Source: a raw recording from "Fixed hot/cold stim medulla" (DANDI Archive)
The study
The authors image live larval zebrafish while the water flowing past is warmed and cooled, and ask how medulla neurons represent hot and cold. Planes were recorded one after another, each in its own run of the temperature sequence.

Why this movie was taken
It is one plane (index 1) of many, from fish 92, 5 days post fertilisation, nac -/-; Elavl3-H2B:GCaMP6s, not chosen for what it shows. The plane is aimed at the medulla; the field can include neighbouring regions. The indicator is in neuronal nuclei: each small spot is a nucleus, brighter when its neuron is active. One grey panel, 171 frames, 0-1068 s, each a 6.3 s average, so fast events are blurred; 0.893 µm pixels; fixed contrast, gamma 0.75; light smoothing; no motion or bleaching correction. Speckle is photon noise; focus may drift; the picture may be rotated or mirrored. Approximate temperature (°C): 24.3 at start; 18.3 by 77 s; 24.8 by 104; 23.4 by 135; 29.8 by 163; 27.8 by 195; 32.0 by 211; 30.7 by 322; 18.0 from 417 to 499; 22.9 by 541; 25.1 by 628; about 31 from 659 to 731; 25.5 by 805; 23.8 by 872; 18.6 by 926; 27.9 by 1005; 24.8 by 1050; 29.4 at end.

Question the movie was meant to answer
Does nuclear fluorescence change with water temperature or its changes, and if so, when and in which nuclei?

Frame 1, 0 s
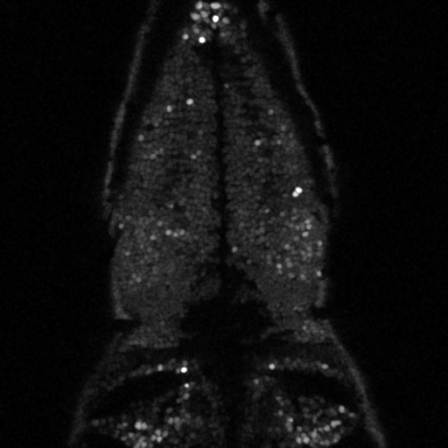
This is the brain of a 5-day-old zebrafish, with neuronal nuclei reporting calcium through H2B-GCaMP6s. The paired, tapering tissue split by a dark midline is probably the hindbrain, its medulla narrowing toward the spinal cord at the bright nuclear cluster. The wider end would then face the midbrain, where bright nuclei beyond dark, cell-poor bands may belong to the tectum or neighbouring territory. The thin lateral outlines are probably skin.

In larval zebrafish, temperature-sensitive trigeminal neurons send axons into the hindbrain. There, earlier work found neurons that rise with heating or with cooling, some tracking temperature and others its rate of change. The coming cold and warm swings should help separate those codes, although nuclear calcium lags firing by seconds, and temperature can itself alter GCaMP brightness.

At about 24 °C, before the first cooling, most medullary neurons appear quiet, forming an even, dim mosaic. Scattered nuclei stand out, notably an adjacent very bright pair in one lateral hindbrain, a short transverse row on the opposite side, and a looser lateral group on the pair's side. These neurons may be spontaneously or tonically active, but high indicator expression would look the same. One frame cannot assign any of them a thermal response.

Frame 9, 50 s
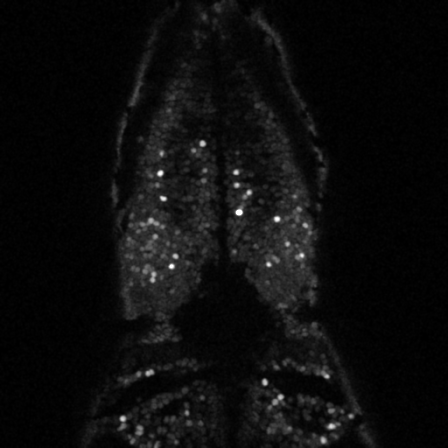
During the first cooling, a sparse set of hindbrain neurons probably becomes active. One nucleus beside the midline appears by 31 s and is intensely bright by 44 s. Others then join it in a loose column on its side, with one or two medial nuclei opposite, while more lateral nuclei light up on both sides by 50 s. Most neighbours stay dim, so a direct temperature effect on GCaMP, which should act on all nuclei, cannot explain this. The staggered onsets suggest different cold thresholds, or recruitment of downstream premotor cells, but spontaneous or swim-related firing remains possible.

The losses mean less. The bright lateral pair and the nuclear cluster at the narrow end fade mostly within 19 s, as the midline gap widens and tissue outlines change, so the plane has shifted in depth rather than those neurons falling silent. Slower drift continues, and could bring some new nuclei into focus; responses to later coolings would be the test.

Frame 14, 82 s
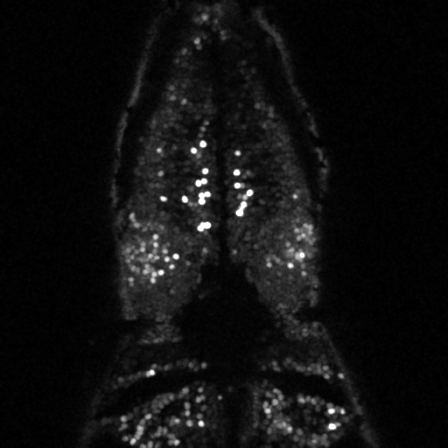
Near the coldest point (18.3 °C at 77 s), the hindbrain's medial response becomes bilateral. The side that had only a few active medial nuclei gains a column of neurons: one near its wide end brightens at 57 s and neighbours join it by 63-69 s, with further recruitment along the column until 82 s. The first column stays bright and adds nuclei, so these cells accumulate calcium rather than flicker, probably under sustained drive shared by both halves. Cooling is the likely source, though a rate code is not excluded while slow nuclear calcium lags firing.

The lateral clusters follow, one side by 69 s and the other mainly by 82 s, and scattered neurons toward the spinal end brighten from about 75 s. Meanwhile, a few lateral nuclei that were bright at 50 s fade while the water is still cooling, suggesting transient or spontaneous activity. Many probable tectal neurons also brighten, medial ones among them, so a broader arousal or motor state may contribute. Tissue outlines stay nearly fixed to 75 s, so the columns' growth is real activity, but the plane begins to shift by 82 s, which makes the last gains toward the spinal end less certain.

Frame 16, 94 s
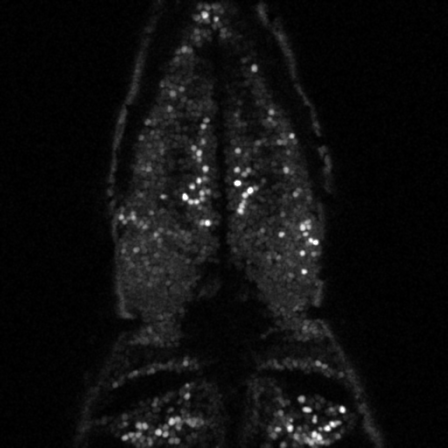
As the water rewarms from its 18.3 °C trough to about 22 °C, the cold-period activity is probably subsiding, and at different rates. The medial columns lose brightness gradually on both sides, yet many of the same nuclei remain well above their neighbours at 94 s. That fits a cold-driven signal fading through slow nuclear calcium clearance. One lateral cluster collapses much faster, mostly by 88 s, while its counterpart keeps a few bright nuclei near the outer edge.

Part of this is a change in depth: the spinal-end cluster that dimmed during cooling returns, the tectal nuclei form a different pattern, and tissue texture changes at the wide end of the hindbrain. The plane may be moving back toward its starting depth as the water warms. Newly bright lateral and spinal-end nuclei could therefore be warming-responsive neurons or cells brought into focus. Only repeated swings can separate these.

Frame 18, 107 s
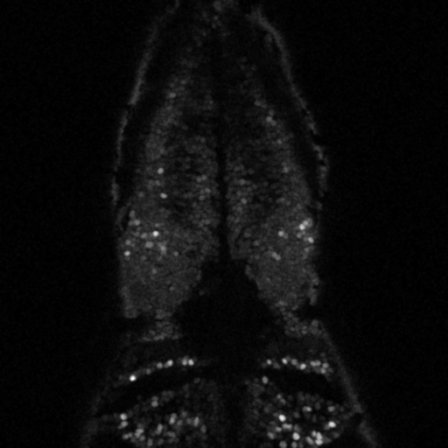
As the water returns to about 24.8 °C, drive to the cold-period medial neurons has probably ended, and calcium is clearing from their nuclei. By 101 s both columns fade sharply, with the same nuclei still recognisable in nearly unchanged tissue, so this step is mostly a real fall in activity. They have lost half their brightness by about 98 s, some 20 s after the water began to warm. Their decline near the starting temperature fits a cold signal, although an end to swimming or arousal would look similar.

The fade is selective: while the columns and one outer lateral cluster drop, a couple of lateral neurons on that cluster's side hold or brighten, and are candidates for warming responses. Neurons in the thin row bordering the tectum-like region also brighten on both sides at 101 s, but they only regain roughly the level they had at 63-75 s, before they dimmed at 82-94 s, so a warming response is not needed to explain them.

The 107 s frame shows a different depth: the spinal-end cluster vanishes and the hindbrain's wide margin changes shape. The columns' final disappearance and the new lateral nuclei therefore cannot be read as activity alone.

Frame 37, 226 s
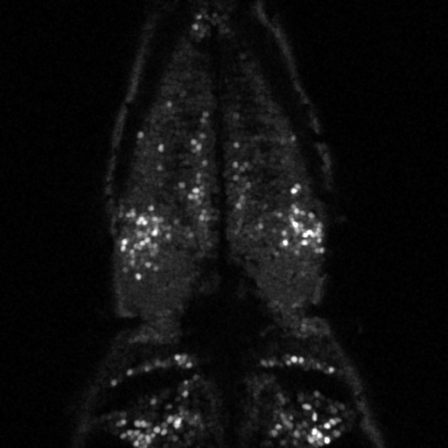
The medial columns now fire in separate episodes that do not follow the direction of the temperature change, so my earlier reading of them as a cold signal was too narrow. They stay mostly quiet near 23-25 °C, a few nuclei stir from 144 s, and both columns light up at 163 s, when the water reaches 29.8 °C. They are dark at 170 s, active again at 176-182 s while the water is cooling toward 27.8 °C, faded by 188 s, and back at 207 s during the climb to 32 °C. Both sides fire together, which suggests a shared premotor, arousal or aversive-drive signal; I cannot match every nucleus to the first cooling.

The lateral clusters follow a different time course. They are sparse at 163 s, strong by 188-201 s, weaker at 207 s, and intense on both sides at 226 s, just past the heat peak, while the columns begin to dim. This could be a delayed or accumulating heat response, or one triggered when warming stops. Depth shifts between 163 and 188 s, but tissue outlines nearly match from 201 to 226 s, so that last lateral surge is mostly real activity.

At 170 s, just after warming gives way to cooling, several nuclei at the hindbrain's outer wide corners light on both sides for about one frame, though the depth is changing then.

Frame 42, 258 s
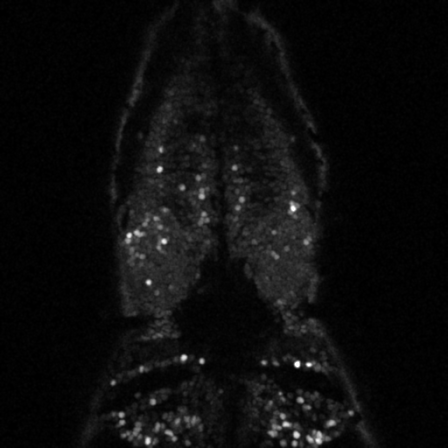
While the water stays hot, near 31-32 °C, the medial columns fire in separate episodes, so they do not simply follow temperature. One column flares at 232 s, far more strongly than its partner and well toward the spinal end, then both dim by 239 s with tissue outlines nearly unchanged. Both are bright again at 245-251 s and fading at 258 s. Bouts of premotor activity, probably swimming or struggling driven by heat, fit this better than a sensory code, and the one-sided flare might be a turn; no behaviour is recorded here. The sustained drive I proposed at 82 s may therefore have been closely spaced bouts.

The lateral clusters instead decline over tens of seconds and do not flare with the columns. They weaken by 232 s in steady tissue, suggesting adaptation after the heat peak. Their near-collapse on one side by 251 s is less certain: the plane shifts between 239 and 245 s, when the spinal-end cluster disappears.

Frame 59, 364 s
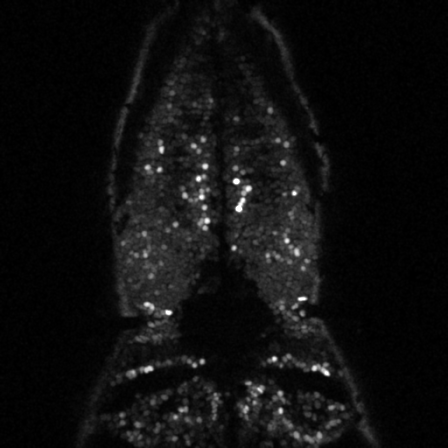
Falling temperature now probably recruits the medial columns. Through the hot hold at about 31 °C they keep firing in bouts shared by both sides, brightest at 270, 283, 302 and 314 s and nearly dark between some of them. The bouts stop by 320 s, just before cooling begins, and apart from a weak flicker at 333 s both columns are silent to 346 s. One column then relights at 352-358 s and the other by 364 s, when the water is near 25 °C and falling fast. They were mostly quiet at this temperature before, so my 226 s reading needs widening: rapid change, or the swimming it provokes, can also engage them.

The lateral heat clusters dwindle during the hold in steady tissue and are nearly gone by 339-346 s, strengthening the case for adaptation, although the water also drifts down by 1-2 °C. One lateral neuron toward the spinal end instead stays bright until 327 s and dims with cooling, making it a candidate for tracking heat.

Neurons at the hindbrain's outer wide corners begin to light at 333-339 s, before the columns, and may signal early cooling. Medial tectum-like nuclei join from about 358 s. Depth shifts by 364 s, as the tectal pattern and spinal-end nuclei show, so new lateral nuclei, mostly nearer the wide end than the heat clusters, are less certain.

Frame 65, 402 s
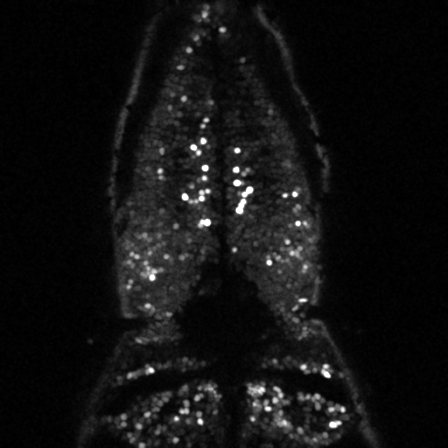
Deep cooling now holds the medial columns in sustained activity. Both dip at 371 s, then recover; from 383 to 402 s, as the water nears 20 °C, the same compact group of nuclei on one side stays intense. The opposite column fills in later, its spinal-ward members lighting by 396 s. This resembles the first cooling, so it supports a repeatable cold-related drive alongside the separate hot-water bouts. Continuous firing or closely spaced bouts would look alike here.

Lateral neurons near the wide end build up on both sides from about 377 s, one medial to its cluster appearing at 383 s and still lit at 402 s. The outer-corner neurons are bright until 383 s but fade by 402 s while cooling continues, suggesting an early-cooling, rate-like or adapting signal.

Spinal-end neurons brighten mainly from 390 s, as in the first cooling, and more tectal neurons are bright. But the tectal pattern also rearranges, so slow depth drift may contribute to these changes and to the corner fade; the columns' nuclei stay recognisable.

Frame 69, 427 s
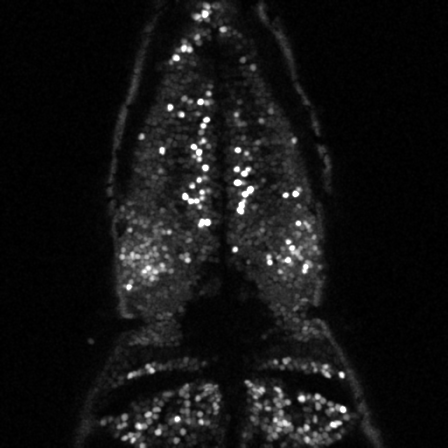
The medial columns remain strongly driven as the water reaches its floor (18.0 °C from 417 s), and recruitment spreads around them. Most column nuclei stay intense through 427 s, while dimmer members on both sides brighten by 415 s. On one side, a few neurons farther toward the spinal end also light up from 408 s and remain bright. Activity outlasts the cooling ramp by about 10 s, but slow nuclear calcium makes this too short to separate a cold-level code from a rate code; the hold should help.

The lateral populations near the wide end also gain active neurons, becoming denser on both sides, so they probably integrate or respond late to cold. Responses are not uniform: of two neighbouring lateral neurons, one brightens and holds while the other fades after 408 s. Because nearby nuclei keep their positions, different adaptation or input is likely. The remaining corner signal disappears by 421 s, but a slight depth change may contribute there and in the tectum.

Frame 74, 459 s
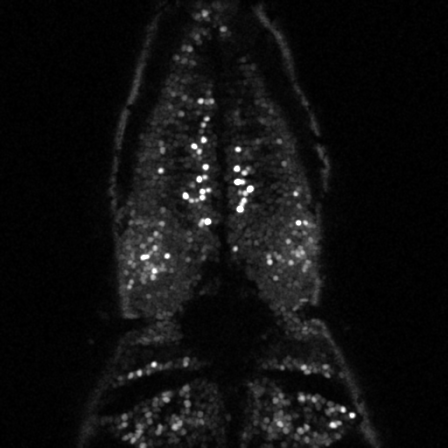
The medial columns are still being driven more than 40 s after the water settled at 18 °C. Most of the same nuclei on both sides stay intense, whereas earlier these columns faded within about 20 s when drive ended, so slow calcium clearance alone cannot explain this. A pure cooling-rate code is now unlikely for these cells, and my 364 s emphasis on rapid change was too strong; a cold-level signal, or cold-sustained premotor activity, fits better. The brightest nuclei are clipped, so modest adaptation could be hidden.

Other neurons do adapt, or lose input. The medial tectum-like nuclei that lit as the water cooled fade while it stays cold, most clearly on one side, and have lost over half of their rise by 440 s, as a cooling-rate or adapting signal should. One lateral neuron drops by 433 s, a lateral pair on the opposite side fades stepwise from 440 s, and the lateral cluster on that pair's side weakens by 446 s, ahead of its counterpart. Spinal-end and spinal-ward neurons dim from 446 s. Most of these losses come while the columns hold steady and the tissue texture changes little, pointing to population differences; a depth change sets in only around 459 s and may add to the latest losses, including a few column nuclei.

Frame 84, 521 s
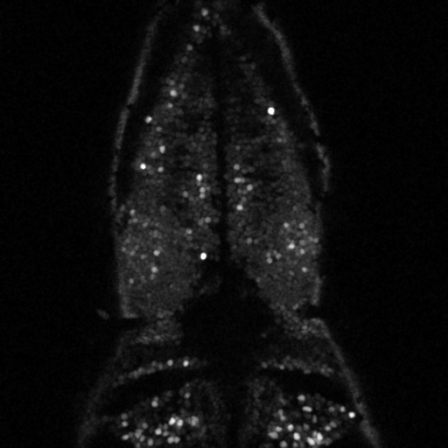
The medial columns are driven throughout the 18 °C hold, then lose that drive soon after rewarming begins at 499 s. Their compact core stays intense on both sides to 509 s, more than 80 s after cooling stopped, strengthening a cold-level or cold-sustained premotor signal over a cooling-rate code. By 521 s the same nuclei are recognisable but dim, although the water is only about 20-21 °C, a temperature at which the core was intense during cooling. They fall to half about 20 s after the water starts to warm, much as after the first trough, so the end of cold drive followed by slow nuclear calcium clearance could explain the fall; warming may also withdraw the drive.

The spinal-ward column members drop out by 471 s, alongside a depth change. The lateral clusters fluctuate during the hold, with a second rise at 490-496 s, and fade on rewarming, more completely on one side.

At 515 s, one neuron near an outer edge toward the spinal end and one beside the midline near the wide end brighten abruptly in tissue little changed from 509 s, so they are good candidates for responding to warming onset. By 521 s others join near the opposite outer edge, but the tectal and spinal-end patterns also rearrange then, so a depth shift could have revealed those and exaggerated the columns' fall.

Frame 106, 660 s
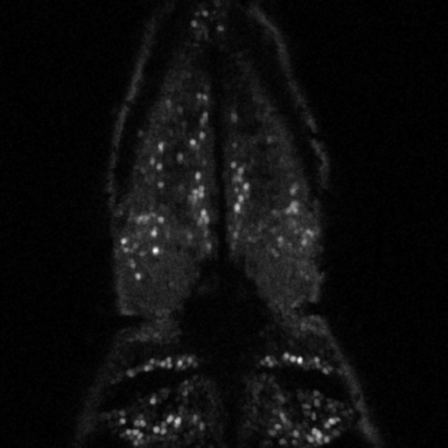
The medial columns switch off near neutral temperature and are driven again as the water heats. They are silent by 547 s and at 565 s, while their closely packed nuclei remain well resolved. At 591-597 s both columns are active although the water is only drifting from 22.9 to 25.1 °C, and by 609 s they are quiet again. That episode fits a spontaneous swim or arousal bout better than a temperature code; blurring at 591 s could be movement during a bout, though a focus shift is also possible.

At 635 s, soon after faster warming begins, both columns relight in tissue little changed from 616 s, so this recruitment is real. They are active to 647 s, nearly silent at 653 s and active again at 660 s, near 31 °C, so heat again evokes bouts rather than steady firing. The last bout extends spinal-ward, mainly on one side, but renewed blur makes the extent uncertain.

The lateral clusters are partly independent: one is active from 578 s, and at 616 s while the columns are silent. The tectum-bordering row brightens on both sides by 584 s while the water only drifts, and then strengthens on just one side to 647 s, which is weak support for a warming response. The isolated neurons bright at 521 s are gone by 547 s, so they did not track warmth steadily, or left the plane.

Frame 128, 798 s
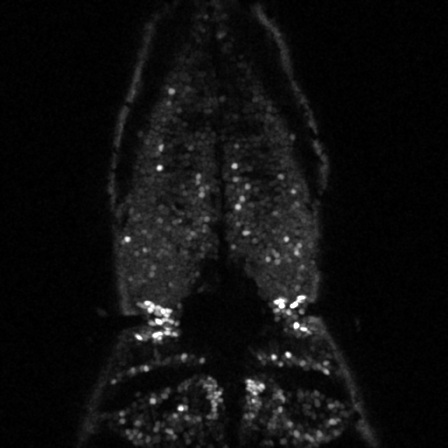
Cooling from the 31 °C hold now recruits compact groups of neurons at both outer wide corners of the hindbrain. Their nuclei are dim but resolved at 773 s, rise from 785 s and are intense on both sides by 798 s, near 26 °C, while the medial columns, which flared at 792 s, are only moderately active. Corner neurons also lit early in the previous cooling, which strengthens a cooling-onset or rate signal. They may be cerebellar granule cells relaying sensory or motor input, but that is a guess from their dense packing. Medial nuclei in the tectum-like region join them, starting slightly earlier. The narrowed midline and changed spinal-end texture suggest a depth shift, which could exaggerate the surge.

During the hold, the columns fire in further bouts, strongest at 716 s and again at 735 s with weaker activity between, fitting episodic premotor drive. The lateral clusters surge on both sides at 672 s, although the depth changes with it, and are still active well after cooling begins at 731 s: they fade gradually and are largely gone only by 773-779 s, near 28 °C. The steady adaptation proposed at 364 s is therefore not a fixed property; heat-dependent, fluctuating activity fits better. One lateral nucleus stays bright through cooling to 798 s, so it does not simply report heat.

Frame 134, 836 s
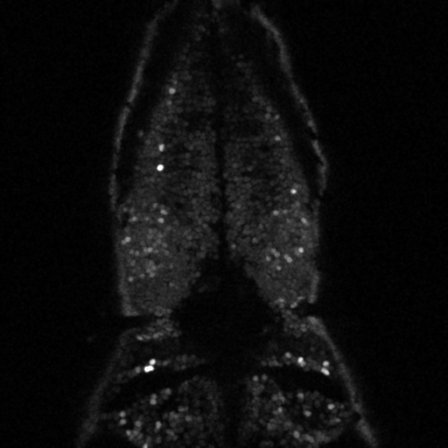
The outer-corner neurons probably lose their drive as rapid cooling gives way to slow drift after about 805 s, near 25.5 °C. They remain intense on both sides to 817 s, then fade, one side ahead of the other, and are dim by 836 s with their packed nuclei still resolved. That makes a real fall in activity likely, and supports a cooling-rate signal blurred by slow nuclear calcium clearance. Medial tectum-like nuclei fade alongside.

The medial columns flare together at 804-810 s, extending spinal-ward, and are almost silent by 823 s. In the previous cooling they also flared near 25 °C, but stayed active as the water kept cooling, so continued cooling or deeper cold may be needed to sustain them. A brief swim bout is an alternative. A few lateral neurons dim during the flare and recover afterwards, perhaps through inhibition, or a transient depth shift.

Some tectum-bordering row neurons stay bright to 836 s without warming, so the row does not simply report heat.

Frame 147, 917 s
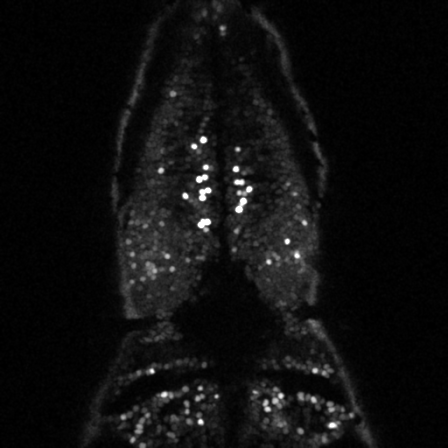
Renewed fast cooling recruits the medial columns for a third time, strengthening a repeatable cold-related drive. Slow drift near 24 °C evokes only a one-sided episode: several nuclei light by 848-861 s, then mostly fade by 880 s, like a spontaneous or premotor bout. As cooling steepens after 872 s, neurons on both sides join from 886 s, and by 917 s, nearing 19 °C, the core is intense. Most nuclei bright at 905 s keep their positions, so the late build-up is real; cold level and cooling rate remain mixed on this ramp.

The outer-corner neurons stay dim although the water cools quickly and their packed nuclei remain visible. My 836 s reading of a general cooling-rate signal was therefore too broad; they may respond to cooling from heat. The medial tectum-like nuclei, which brightened with the corners at 798 s, part company with them: they climb from 892 s, so they follow cooling from neutral temperature too.

One lateral neuron stays bright to 905 s, then dims as the columns peak, perhaps through cold-related inhibition. Other tectal neurons also brighten by 905-917 s, suggesting broader arousal, but the reappearing spinal-end nuclei indicate that depth drift may contribute.

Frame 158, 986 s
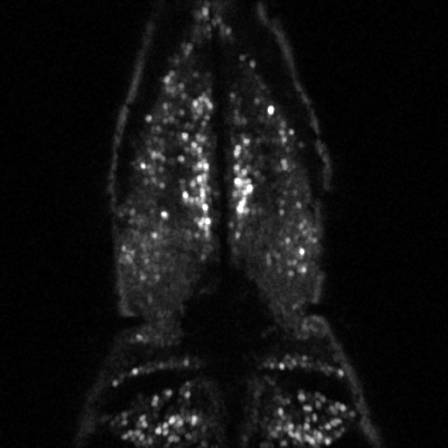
The medial columns stay driven throughout a second cold hold. The same core nuclei are intense on both sides to 974 s, almost 50 s after cooling stopped, while the water remains near 18.3 °C until 972 s. Earlier these columns faded within about 20 s, so slow calcium clearance is an unlikely explanation, although clipping may hide a partial decline. As in the first hold, a cold-level signal or cold-sustained premotor activity fits better than a cooling-rate code. They are still bright at 986 s, but the water has been warming for only about 14 s, too briefly to say that they outlast the cold.

Other neurons differ. The medial tectum-like nuclei peak by 936 s and lose about two thirds of their rise by 961 s with the water still cold and the tissue steady, as they did in the first hold; they adapt, or report cooling itself. Both lateral clusters surge at 930 s, near the end of cooling, then fluctuate; by 974 s one has weakened while its counterpart keeps a row of bright nuclei. Several lateral neurons on the weaker side light by 955-961 s, still in the cold, so they are late cold responses or spontaneous activity.

At 986 s many more nuclei appear throughout the medulla, but smeared nuclei, the returning spinal-end cluster and a changed tectal pattern indicate movement or a depth shift. A struggle is possible; widespread recruitment cannot be concluded.

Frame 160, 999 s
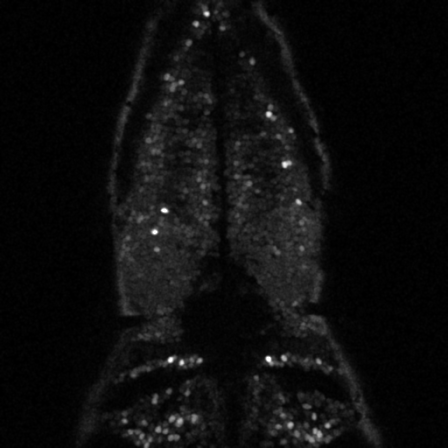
The medial columns lose their cold-period drive soon after rewarming begins at 972 s. They weaken at 993 s and are almost silent by 999 s, with some of the same nuclei recognisable as dim spots, so much of this fall is real. They reach half brightness about 23 s after the water starts to warm, close to the roughly 20 s seen in both earlier rewarmings. The water is near 25-26 °C by then, against 20-21 °C last time, because this ramp is about twice as steep. A fixed lag after cold ends, through slow nuclear calcium clearance or a drive that briefly persists, therefore fits better than a switch-off temperature. The narrowed midline and altered tectum indicate a depth shift that probably exaggerates the last step.

At 993 s, many spinal-ward nuclei are still lit and now sharp, so the broad recruitment I doubted at 986 s was at least partly real.

The lateral clusters also fade, mostly by 993 s. Isolated neurons near both outer edges toward the spinal end, including one that lit at the previous rewarming, are brightest at 986-993 s and fade by 999 s. That repeat suggests a brief response to warming onset, or to the struggle it provokes. Other isolated lateral neurons hold or brighten to 999 s on both sides, but the depth change could have revealed them.

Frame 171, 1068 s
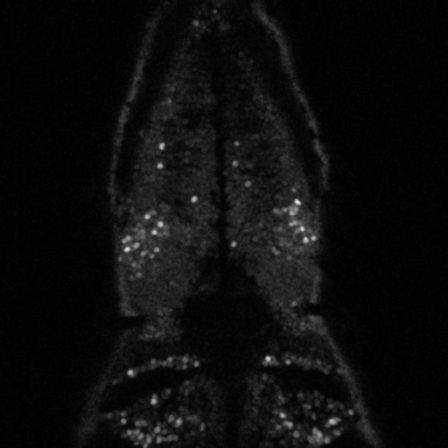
Final rewarming probably re-engages the lateral clusters and begins recruiting medial neurons. The columns stay silent while water cools from about 28.3 to 24.8 °C between 1018 and 1050 s; at 1068 s, near 29.4 °C, scattered nuclei light beside the midline on both sides, sparser than at the similar temperature at 163 s. Recent history or motor state may set how many join.

The lateral clusters look fuller by 1024-1030 s, but the plane returns from a large depth excursion at 1005-1018 s just then, so a build-up during mild cooling is not established. Both are subdued at 1055 s, then clearly more active on rewarming to 1068 s in similar tissue, which supports a real warming component. The depth changes also make the loss of the isolated neurons bright at 999 s inconclusive.

The outer-corner neurons stay dim, so cooling from mild warmth is not enough for them. One midline neuron brightens from 1030 s and dims on rewarming, partly recovering by 1068 s. It also lit at 622 s, when the water was only drifting, so it is a weak candidate for a cooling response.

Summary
In larval zebrafish, thermal input reaches the hindbrain through trigeminal axons. Here, water temperature engaged several medullary populations within a mostly dim nuclear mosaic. Medial columns flanking the midline lit during all three strong coolings and stayed bright through both holds near 18 °C (417-499 and 926-972 s), so they did not need ongoing cooling. They fell to half brightness about 20 s after each rewarming began (98, 518 and 995 s). They also fired in short bouts on both sides in warm water (163-314 and 635-810 s) and once near neutral temperature (591-597 s). This fits a premotor or arousal network that strong thermal drive engages, though no behaviour was recorded.

Lateral neurons near the wide end rose in every cold period. More spinal-ward lateral clusters peaked just after the heat peak (226 s), dwindled by 346 s and were active again in the next hot hold and on final rewarming (1068 s), but they fluctuated and also rose in cold. Outer-corner neurons lit as cooling from heat began (333-383 and 785-817 s), then faded, and stayed dim at the third strong cooling. Medial tectum-like nuclei rose with each cooling from cold or heat and faded during both cold holds. Repeated depth shifts obscure some individual onsets and losses.

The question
Partly answered. Nuclear fluorescence does change with temperature, in selected nuclei rather than uniformly, so a direct thermal effect on GCaMP cannot explain the pattern. Medial columns give the clearest sustained cold response: intense at 82, 415-509 and 911-974 s, quiet at 565 and 836 s. Wide-end lateral neurons are also active in all three cold periods, and were so in the two neighbouring planes of this fish, recorded separately. Medial tectum-like nuclei favour cooling itself, losing well over half of their rise within about 35 s of the water settling (by 440 and 961 s). Spinal-ward lateral clusters favour heat (226, 1068 s) less selectively, and outer-corner neurons favour cooling from heat. Individual codes remain unresolved: columns also fire in heat, and depth drift, 6.3 s averaging, clipping, slow nuclear calcium and unrecorded swimming prevent firm assignment to level, rate or movement.

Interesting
1. Lateral neurons active in cold (427 s) lie nearer the wide end than those active in heat (226, 1068 s), on both sides. This could be a coarse hot-cold map. Confidence is moderate for the cold end, which repeats in neighbouring planes, and low for the heat end, whose cells also respond in cold. Volumetric imaging with registered nuclei and repeated, randomised steps would test it.

2. Three populations part company in cold: columns hold, medial tectum-like nuclei fade while the water stays cold, and corner neurons ignore cooling from neutral temperature. This could separate cold level, cooling rate and relief from heat. I am moderately sure of the differences, less of the codes. Holding at several temperatures, with tail or motor-nerve recording with and without paralysis, could separate sensory codes from motor state.

3. The columns lost half their brightness about 20 s after each rewarming began, although the water had by then reached about 21 °C in one case and 24-25 °C in the others. A fixed lag after cold ends fits better than a switch-off temperature. Confidence is moderate, because clipping and depth shifts affect the fall. Rewarming at several speeds with a faster cytosolic indicator would test it.

